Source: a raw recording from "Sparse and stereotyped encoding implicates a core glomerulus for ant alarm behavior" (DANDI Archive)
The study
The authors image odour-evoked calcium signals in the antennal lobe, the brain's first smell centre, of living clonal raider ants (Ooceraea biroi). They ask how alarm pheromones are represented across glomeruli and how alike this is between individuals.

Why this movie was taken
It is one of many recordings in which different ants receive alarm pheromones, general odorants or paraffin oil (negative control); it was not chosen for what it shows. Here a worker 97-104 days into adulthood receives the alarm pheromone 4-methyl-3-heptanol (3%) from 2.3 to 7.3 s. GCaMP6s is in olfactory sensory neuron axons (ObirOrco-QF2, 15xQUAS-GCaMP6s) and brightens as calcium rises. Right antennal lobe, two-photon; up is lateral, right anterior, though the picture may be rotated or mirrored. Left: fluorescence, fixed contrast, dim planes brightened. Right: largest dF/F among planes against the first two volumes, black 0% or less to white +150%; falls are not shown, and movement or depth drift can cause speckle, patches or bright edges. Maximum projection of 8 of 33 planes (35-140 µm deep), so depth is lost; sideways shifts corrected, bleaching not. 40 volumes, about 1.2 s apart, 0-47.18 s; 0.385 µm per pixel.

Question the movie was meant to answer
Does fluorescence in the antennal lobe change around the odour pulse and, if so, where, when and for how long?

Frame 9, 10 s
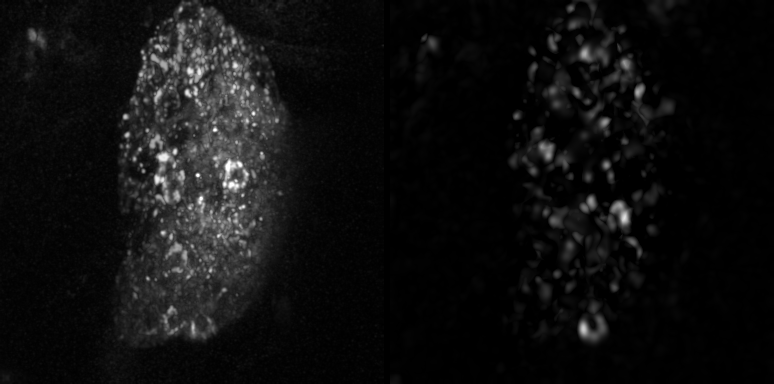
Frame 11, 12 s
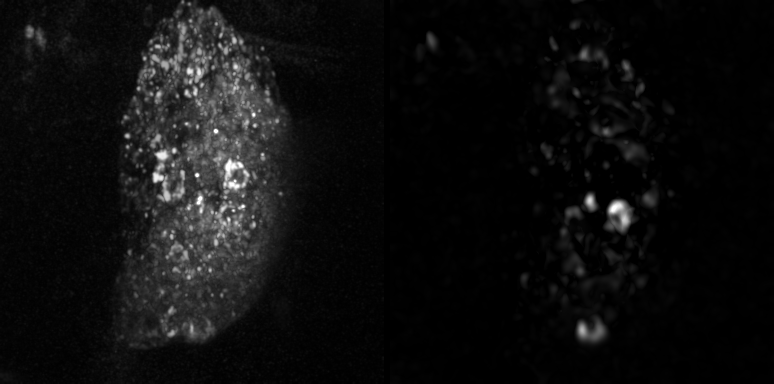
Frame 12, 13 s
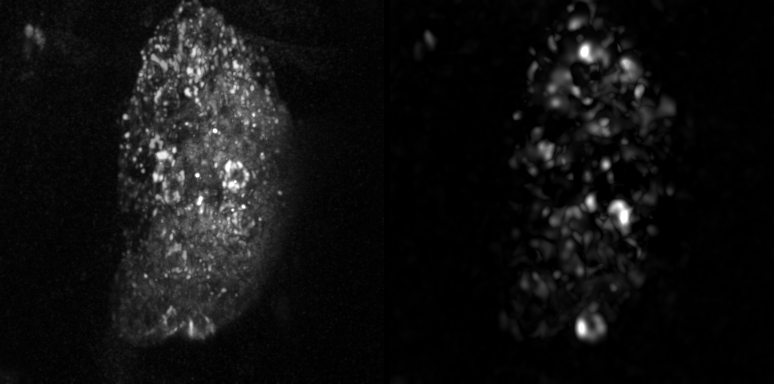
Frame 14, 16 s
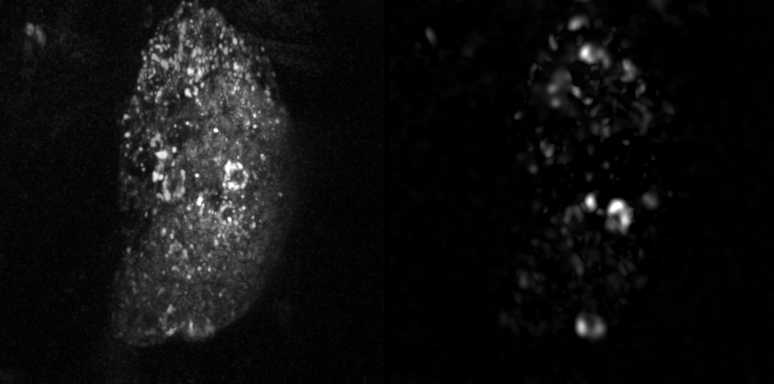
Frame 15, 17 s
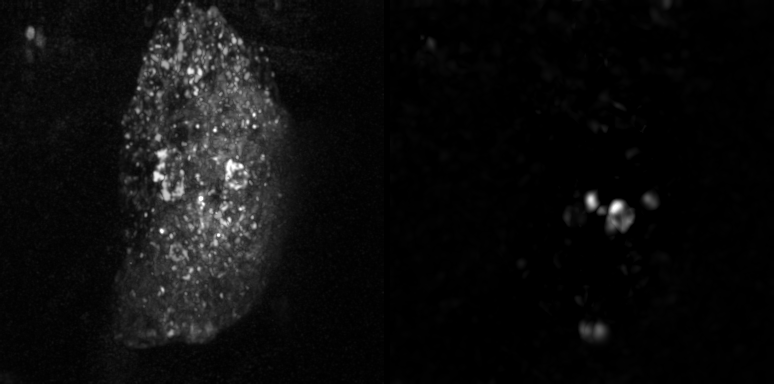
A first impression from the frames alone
Sensory axon calcium rises mainly after the pulse, peaks about 13 s after it and lasts beyond 20 s. Seen: the central cluster starts to rise at about 8 s, just after the valve closes at 7.3 s. The neighbour peaks at about 134% near 21 s, is still about 91% at 28-29 s, and falls to about 20% by 46 s. The cluster stays bright in volumes where nearly all other flecks vanish (17, 22, 23 and 27 s). Established: GCaMP6s decay alone cannot give a signal that keeps rising for many seconds after input ends. Inference: the axons keep receiving drive, either from pheromone lingering in the air, on the cuticle or in sensillum lymph, or from persistent spiking or weakening presynaptic inhibition. Because only sensory axons are labelled, the prolongation is already present at the input to the brain. That could hold an alarm signal well beyond the stimulus. The notes report a similarly slow cap and ring in a second recording of this ant with the same pheromone.

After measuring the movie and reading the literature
Ant scent nerves stay active after alarm odour
In both recordings of one ant given a 5-second puff of one alarm odour, a small patch of smell-nerve endings was still glowing 20 to 30 seconds after the puff, but odour at the antenna was not measured and lingering odour could explain it.

The cause of this long response is untested: odour at the antenna was not measured, no oil trial was available, and the other two ants given this pheromone drift too much to judge. What is shown concerns one site in one ant.

Only sensory neurons carry the calcium indicator, so the glow is calcium in the terminals that bring smell into the brain. In the main movie the cap-shaped patch stays near baseline to 7.3 s and rises from 8.5 s to a partly clipped plateau. The tissue moves in depth, and that motion, together with showing the maximum of only 8 of 33 planes, creates most of the flicker. I therefore compared only volumes in which the lobe had returned to its starting depth. There the cap still reads 134% at 24-31 s and its neighbour 96%, and in the four best-matched volumes no other patch passes 50%. Projection could have produced the late speckle, much of the hook and the posterior ring's brightness, but not these two patches. After 31 s depth matching is poor, so the decay time is approximate.

The second recording of the same ant narrows the claim. Cap persistence repeats in 2 of 2 heptanol recordings: it is still 205% at 41 s at matched depth, so the plain half-fall of 25 s was a depth effect. A post-pulse onset holds in 1 of 2, because here the cap starts at 6.0 s, inside the pulse. The small neighbour appears in 1 of 2. With another alarm pheromone, 0 of 5 sites respond in this ant despite similar movement. A fourth ant, given the ketone, shows a briefer focal response with half-fall at 23 s, at a site not matched to the cap.

Indicator decay alone cannot make a signal continue to rise, as the reader says. But continuing drive need not be neural memory. The group's follow-up paper describes a 3 s odour delay, usually no responses in frames 1-5, a peak window of frames 9-14 and integration to frame 40: late, slow curves are expected in this rig. Slow arrival and clearance of odour leads (inference, about 55%). Slow receptor neurons come second (about 30%). Against pure delivery, an early spot beside the cap hints that odour had arrived by 3.6 s, although its early rise does not repeat.

The nearest paper opened, PMC5696509, already shows fly receptor axons that do not recover within 15 s, independently of measured odour duration. What remains new is an ant example. The source paper was not readable; the follow-up's Figure 3C caption indicates plotted time courses that include its ants.

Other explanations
- Receptor-neuron-specific slow kinetics or sustained firing after odour has gone (about 30%). For: slow Drosophila OSN axon responses, incomplete at 15 s and uncorrelated with measured stimulus duration; sites differ in time course here. Against: no direct test; unequal sensitivity to slowly clearing odour would also make sites differ.
- Weaker presynaptic inhibition or circuit feedback (about 5%). For: presynaptic GABA receptors sharpen offsets in fly terminals. Untested here.
- GCaMP6s decay or calcium extrusion alone (about 5%). Established kinetics cannot give the continued rise; may lengthen the fall.
- Depth drift, projection or display artefact (about 3% for the existence of the cap signal). Against: matched volumes and the flat control with similar movement. It does shape the details: cap brightness tracks depth late on (r = 0.59 main, 0.80 other6, frames 25-40; and 0.91 in other6 frames 10-24), and clipping flattens peaks.
- Spontaneous bursts (about 2%). Against: same site in both heptanol recordings and not with the other pheromone; but only three recordings of this ant.

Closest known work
Nearest: PMC5696509 (opened): Drosophila OSN axon imaging; slow responses to 1 s pulses generally not recovered within 15 s, response duration uncorrelated with measured odour duration (r = 0.06). Same kind of finding; it measured the odour, which is missing here. Left as new: only an example in an ant, for one alarm pheromone and one site in one animal.
- PMC11265976 (opened, methods, legends and passages): same species, rig and labelled neurons; peak window after the pulse and plotted traces; 48% dose and age comparison; duration not discussed in passages read.
- PMC5960692 (opened, passages): post-stimulus responses in fly receptor axons with nearly rectangular, verified odour pulses.
- PMC4994068 (opened, passages): sustained peripheral OSN firing sharpened at terminals by presynaptic GABA receptors.
- PMC9941220 (opened, passages): identifies 4-methyl-3-heptanol as this ant's alarm pheromone; no glomerular timing.
- PMC11449909, PMC3414785 (abstracts only): moth stimulus-duration coding; an esterase shaping fly pheromone response dynamics.

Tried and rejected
- Depth drift as the cause of the cap: rejected by matched volumes and the flat other-pheromone control.
- 'Mainly after the pulse' as a fixed feature: rejected, 1 of 2; trial 2 starts at 6.0 s.
- Peak exactly 13 s after the pulse: not precise (clipping, depth); trial 2 left-panel peak 10.9 s.
- My own half-fall of 25.4 s for trial 2: withdrawn; the cap is still 205% at 41 s when depth is best matched.
- Small neighbour as a reproducible site: rejected, 1 of 2; planes 15 um apart could miss it.
- Hook lower limb and posterior ring for timing: rejected in the main movie (depth-dependent).
- Early spot as odour-arrival marker: not secure; trial 2 had an early spot elsewhere.
- Two other heptanol ants as replicates: untestable.
- A slow ring in the other-pheromone movie: at the edge of a bright, drifting ring glomerulus; not counted, though a real slow response there is not excluded.

